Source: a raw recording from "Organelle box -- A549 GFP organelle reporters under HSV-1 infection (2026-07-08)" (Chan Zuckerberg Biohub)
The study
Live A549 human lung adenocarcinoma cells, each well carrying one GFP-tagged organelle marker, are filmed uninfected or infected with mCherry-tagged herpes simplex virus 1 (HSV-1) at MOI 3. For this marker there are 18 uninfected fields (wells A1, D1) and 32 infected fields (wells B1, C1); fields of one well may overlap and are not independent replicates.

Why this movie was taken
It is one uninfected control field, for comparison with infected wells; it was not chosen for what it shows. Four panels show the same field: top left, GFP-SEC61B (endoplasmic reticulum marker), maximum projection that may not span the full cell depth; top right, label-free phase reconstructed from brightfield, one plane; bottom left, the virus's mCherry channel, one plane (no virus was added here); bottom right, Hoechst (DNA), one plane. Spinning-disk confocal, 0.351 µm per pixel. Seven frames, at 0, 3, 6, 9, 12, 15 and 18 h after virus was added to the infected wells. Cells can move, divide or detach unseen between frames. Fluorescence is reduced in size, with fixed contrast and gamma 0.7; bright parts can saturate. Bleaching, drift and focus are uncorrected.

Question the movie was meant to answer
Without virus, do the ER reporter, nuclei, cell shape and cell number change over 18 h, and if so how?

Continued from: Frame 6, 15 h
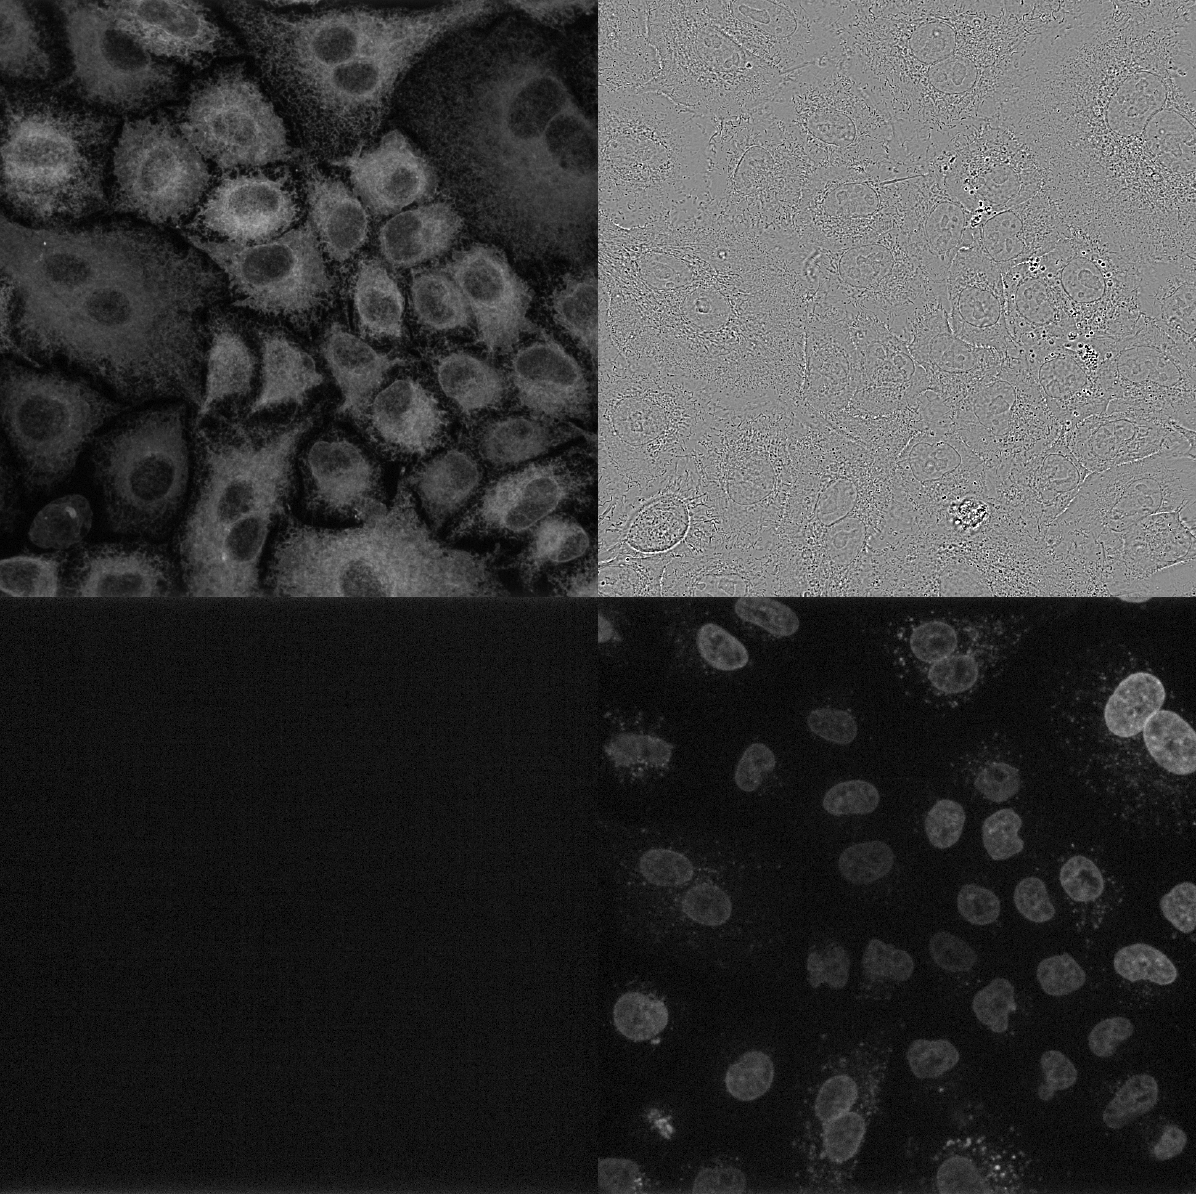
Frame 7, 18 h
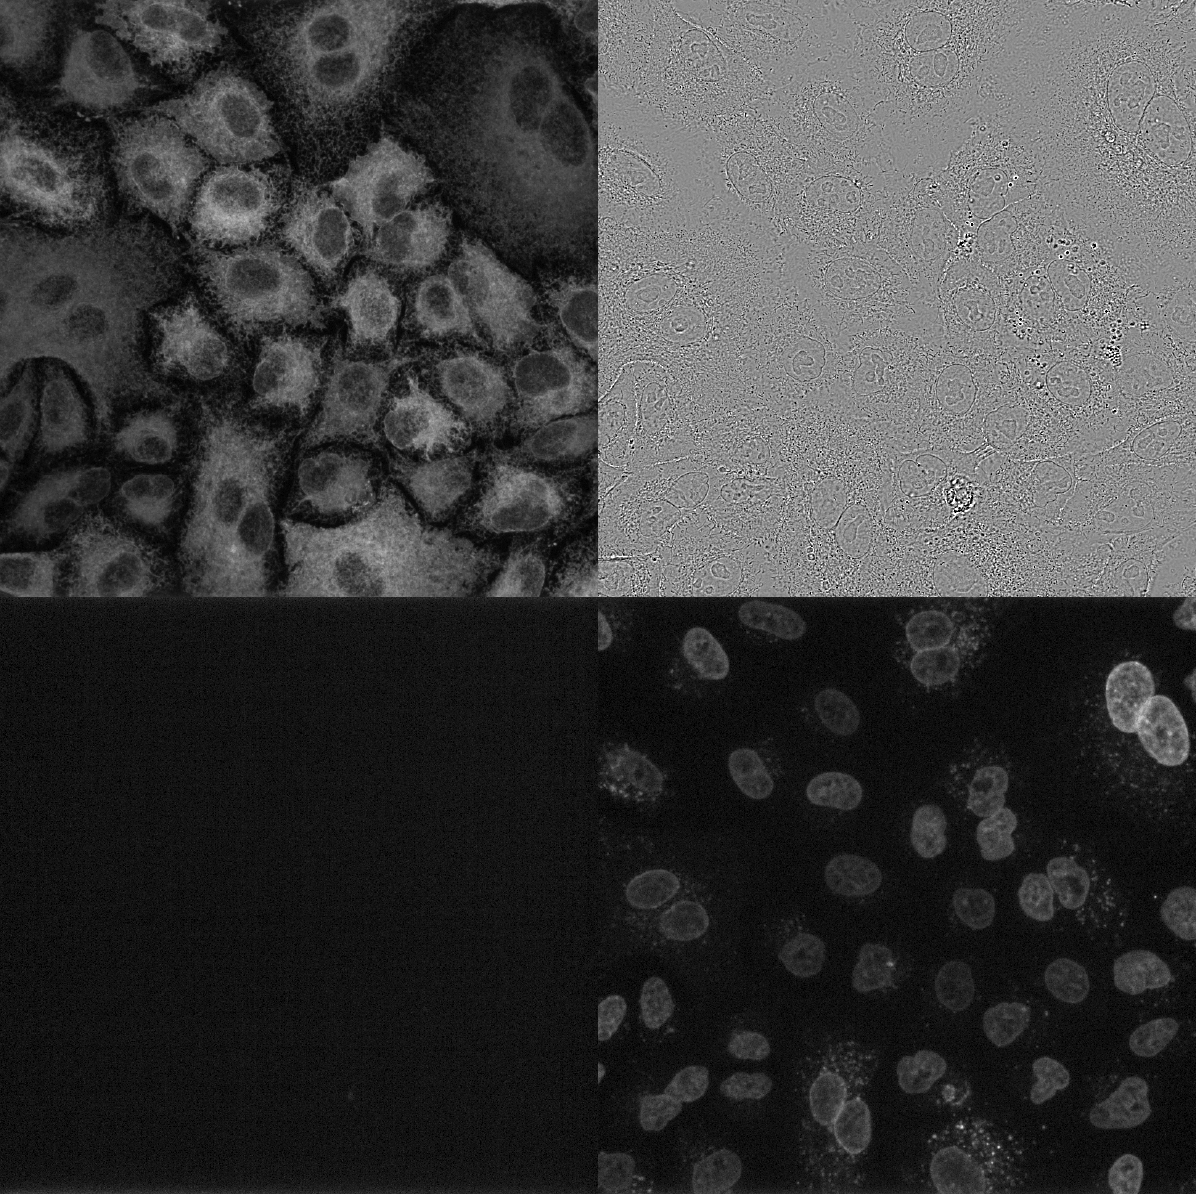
Three divisions finish at the lower left, turning three cells into three pairs. The cell rounded at 15 h is probably replaced by two touching nuclei, though the boundary between those daughters is unclear. Its two neighbours, in interphase at 15 h, appear replaced by pairs too, implying whole mitoses between frames; the nuclei in each new pair hold roughly half the mother's Hoechst signal, as division predicts. SEC61B again forms ER around these small nuclei, without saturated patches.

The creased-nucleus pair separates, spreads and smooths, so that deformation was reversible. In the mirrored pair, however, the notched nucleus keeps its indentation six hours after it was first seen, so nuclear shape does not always recover on this timescale. The ER in several cells lies mostly to one side of the nucleus, probably reflecting polarity or crowding.

Nuclei number in the mid-forties, up from about thirty, despite edge traffic, and I see no mitotic figures. The large binucleate cells have not divided. One faint mCherry speck coincides with a refractile, Hoechst-positive vesicle cluster, probably autofluorescent debris. Without virus, then, growth, crowding and transient mitotic remodelling change this field, while interphase ER stays reticular.

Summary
These uninfected A549 cells spread, crawl and divide until they fill the open substrate. GFP-SEC61B reports an ER network that extends as cells flatten and is rebuilt around daughter nuclei after each mitosis. From 0 to 3 h, cells mainly spread and migrate. At 6 h, one cell is in late anaphase or telophase. At 9 h, its probable daughters are in interphase and two other cells have rounded up with condensed chromosomes and no ER mesh; one holds saturated GFP patches. By 12 h both have probably divided, along with several neighbours. At 15 h the new cells have spread and another cell enters mitosis. By 18 h, it and two neighbours have apparently become pairs, about twelve probable divisions in all. The large binucleate cells stay undivided. ER in several small cells ends up compact and jagged, mostly beside or around the nucleus, perhaps because recent division and crowding leave little thin periphery.

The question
The movie answers this largely, for one field. Nuclei rise from about 32 at 0 h to about 46 at 18 h, but binucleate cells and edge traffic make this an imperfect cell count. Shape changes from tapered, isolated cells (0 h) to a nearly closed layer (15 and 18 h), with cover rising from about 70% to over 95% of the field. Mitotic nuclei condense (6, 9, 15 h), and daughters are small and sometimes creased (15 h); interphase nuclear area shows no sustained trend, while Hoechst brightness per nucleus falls, including in an undivided giant. Interphase ER stays a continuous network, though more compact in some cells by 18 h; mitotic ER loses its mesh. Mean GFP per covered area drifts down by about a sixth, unevenly, and two other uninfected fields fall similarly, so spreading, bleaching or focus must be allowed for before a decline is credited to virus. mCherry stays essentially absent, apart from one faint speck over probable debris at 18 h. One field cannot give variability.

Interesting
First, compact bright ER patches appear in rounded mitotic cells and are absent from their probable daughters. They saturate in one cell at 9 h and are dim in the low-expressing cell at 15 h, but each is at least five times brighter than the rest of that cell's ER; the other 9 h cell has only weak ones. Mitotic cells in another uninfected field of this well carry similar patches, so this is recurrent. Separately, the bright bodies in the lower cell shrink steadily from 0 h and are essentially gone by 12 h, without mitosis. Reversible ER stacking or cleared aggregates would explain this; the loss is clear, the cause uncertain. Electron microscopy, endogenous tagging and ER-phagy inhibition would test it.

Second, at least four binucleate cells, including two giants, persist undivided while neighbours divide. They may be arrested after failed cytokinesis, or simply cycle slowly; 18 h is too short to decide. FUCCI imaging for several days, with p21 staining, would tell.

Third, a lobed, budded nucleus at the lower left (0 to 12 h) becomes nearly round by 15 h and probably divides by 18 h, its two successors each holding about half its Hoechst. Lobing may therefore be mechanical and compatible with cycling; I am moderately sure of the tracking. Imaging lamin and chromatin every few minutes would test it.

